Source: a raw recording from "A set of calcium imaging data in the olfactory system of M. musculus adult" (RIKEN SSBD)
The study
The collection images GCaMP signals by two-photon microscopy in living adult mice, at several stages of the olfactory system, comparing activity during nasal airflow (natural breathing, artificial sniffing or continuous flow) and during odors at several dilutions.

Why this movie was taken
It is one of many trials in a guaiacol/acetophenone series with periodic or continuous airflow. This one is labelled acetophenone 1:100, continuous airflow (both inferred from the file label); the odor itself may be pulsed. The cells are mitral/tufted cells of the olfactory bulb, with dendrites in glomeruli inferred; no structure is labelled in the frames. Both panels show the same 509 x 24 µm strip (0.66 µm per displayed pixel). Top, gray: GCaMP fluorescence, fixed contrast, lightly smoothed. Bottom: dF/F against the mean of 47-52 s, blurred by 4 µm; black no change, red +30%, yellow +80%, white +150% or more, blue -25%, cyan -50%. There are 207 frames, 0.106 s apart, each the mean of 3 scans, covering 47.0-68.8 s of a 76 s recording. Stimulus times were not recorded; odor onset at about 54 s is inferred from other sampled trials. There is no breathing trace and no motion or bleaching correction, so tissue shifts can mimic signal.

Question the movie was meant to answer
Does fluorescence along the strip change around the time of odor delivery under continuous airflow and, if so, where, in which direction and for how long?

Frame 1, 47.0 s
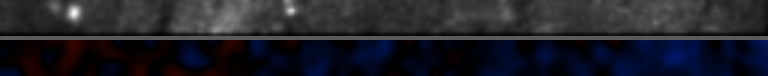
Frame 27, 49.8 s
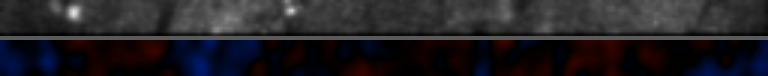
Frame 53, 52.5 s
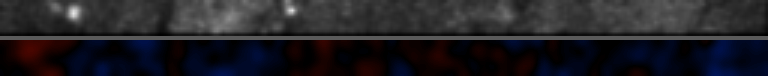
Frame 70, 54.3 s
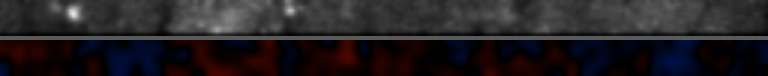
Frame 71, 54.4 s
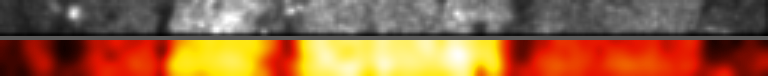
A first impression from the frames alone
Suppression erases much of the resting brightness difference between glomerular territories. Before odor the patch is clearly brightest, and much of the broad far territory outshines the early territory. After about 61 s the raw image is much more uniform: the far territory becomes about as dim as the early one and the patch loses most of its contrast, while the bright spots persist. The early territory also holds near -20% with a nearly fixed texture for about 12 s. Inference: part of the resting pattern is tonic calcium rather than expression or dendrite density, and odor brings several territories near a common floor. Suppression depth would then partly map pre-odor drive, possibly airflow-evoked. Convergence of raw brightness does not depend on the detector offset, although percent depth does. The notes raise a calcium floor only for single territories.

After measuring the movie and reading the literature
Odor dims one glomerular territory to background level
In one strip of a living mouse's olfactory bulb, much of the resting glow of some glomerular territories behaves as ongoing activity that an odor can turn down, but the territories do not fall to one shared brightness, and only one of them reached a repeatable floor in most trials.

The first reader's picture is half right. After acetophenone, the far and early territories become equally dim (195 and 144 fall to 87 and 88), and at 60.9-62.2 s absolute differences between four territories halve in both acetophenone continuous-airflow trials (2 of 6 trials). But mean brightness halves too. Relative contrast is not erased, and over the full late window it rises because the patch rebounds. Pre-gap tissue, last territory and patch bottom out at 67, 120 and 130. There is no common floor.

The tests that would settle the cause cannot be run: airflow off, receptor block, a calcium-independent label and the true detector zero, known here only within about 25 units.

What remains is evidence that resting brightness is partly activity. Before odor, the patch is the brightest territory in 4 of 4 continuous-airflow trials and the early territory in 2 of 2 periodic ones. A fixed expression pattern cannot change rank. The early territory then falls from 1.22-3.22 times its neighbouring dark gap to 0.97-1.00 times in 5 of 6 trials. It holds there for 8-10 s with acetophenone (3 trials), 2-4 s with guaiacol (2 trials), and not in the sixth. In movie 44 its sniff-rate signal vanishes (134 to 0.3) while neighbours still follow the pulses, so the fall is not simply airflow stopping.

The same numbers carry a warning: a territory as dim as a dark gap may have sunk into background. Its surviving texture argues that some indicator signal remains, but not that calcium has reached a floor. Pre-gap tissue shows a repeatable floor in 3 of 6 trials, far in 2 of 6, and the last territory hardly falls. Depth of suppression therefore follows pre-odor level within the early territory, not across territories. Silence of the cells, and an origin in nose or bulb, are inference.

Averaging and smoothing cannot make a seconds-long fall. A single plane can contribute haze, and the excerpt hides recovery. Movement and bleaching are small in 41 and 42; movie 44 shows some spot dimming and shift, and its brightness scale is uncertain (1.26 or 1.15), so I rely on ratios and rank.

The source paper could not be opened; it is probably Iwata et al. 2017 (inferred). The idea is already in print: PMC13116878 reports an uneven basal calcium map of glomeruli, partly airflow-driven and flattened by TTX. Odor suppression of mitral/tufted glomeruli is also known. What is left is one territory in one field of view that odor brings to the same level from different starting points. That is a modest new case.

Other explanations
1. One common floor for all territories (first reader): about 7%. For: early = far = dark gap (87-88). Against: 67, 120 and 130 elsewhere, repeated in 41.
2. Background or haze sets the apparent early and far floor: about 45% as a contributor. For: early/gap ratio 0.97-1.00 at the floor in 5 trials. Against as the sole account: early keeps texture (CV 0.18, r about 0.9 with base). It would not undo the conclusion that brightness above the floor is calcium.
3. Global multiplicative dimming (bleaching, focus, laser): about 3% in 41/42. For: near-constant CV; spots dim in 44. Against: last territory kept, patch rebounds.
4. Indicator insensitive at low calcium rather than silent cells: about 40% as a contributor; not separable.
5. Sensory-neuron adaptation versus bulb inhibition: cannot tell.

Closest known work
PMC13116878 (passages opened) is nearest. Same: resting calcium differs between glomeruli because of activity, partly airflow-driven; topical TTX 'completely wip[es] out map inhomogeneity'. Differs: awake mice, neuron-wide Twitch-2B ratio imaging free of expression confound, drugs and nostril plugging rather than a brief odor. Left as new: only that an odor brought one territory to the same raw level from different starting levels.
PMC11908152 (passages opened): odor suppression in mitral/tufted glomeruli of awake mice, growing with excitation. Same: suppression below baseline. Differs: dF/F; no raw floor comparison in the passages read.
PMC6597857, PMC8059884, PMC5179112, PMC3610170 (abstracts only, not opened): inhalation-linked M/T activity and its drive. Same: airflow- or sniff-linked activity. Differs: no floor analysis in the abstracts.
Iwata et al. 2017: not available, not opened.

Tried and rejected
Measurements that went against the reading: relative contrast not erased and rising over the full late window; separate floors; last territory unsuppressed; far suppressed in 2 of 6 and pre-gap in 3 of 6; guaiacol floors brief; no floor in 48; early floor equal to the dark gap; spot dimming and shift in 44.
Scale of 44: colour calibration gives a gain of 1.26 if black level is shared; an independent texture ruler gives 1.15 with r 0.78, only rough agreement. Rescaled early floor in 44 is about 89 with 1.26 and about 82 with 1.15. In 48 the brief minimum is 88.7 unscaled but 136 rescaled. I therefore rely on the scale-free early/gap ratio and rank order, noting that the gap may carry stray light from early.
Minima are biased low by selection, so fixed windows were added: early at 61.5-62.5 s is 87, 90, 90, 95 and 90 rescaled.
Could projection, averaging or excerpting produce it? Averaging 3 scans, smoothing and the dF/F blur cannot create a fall lasting seconds and would only mix territory edges; measurements used the gray panel inside territory borders. A single plane means out-of-focus light can set the floor. The excerpt ends at 68.8 s, so recovery is unseen, and starts at 47 s, so earlier history of the baseline is unknown.
Rejected: offset as sole cause (offsets -180 to +40); bleaching or focus in 41/42. First photon-noise fits for 44-46 were inflated by activity and redone. The table in a check was cut off at movie 45 and is replaced by a check.

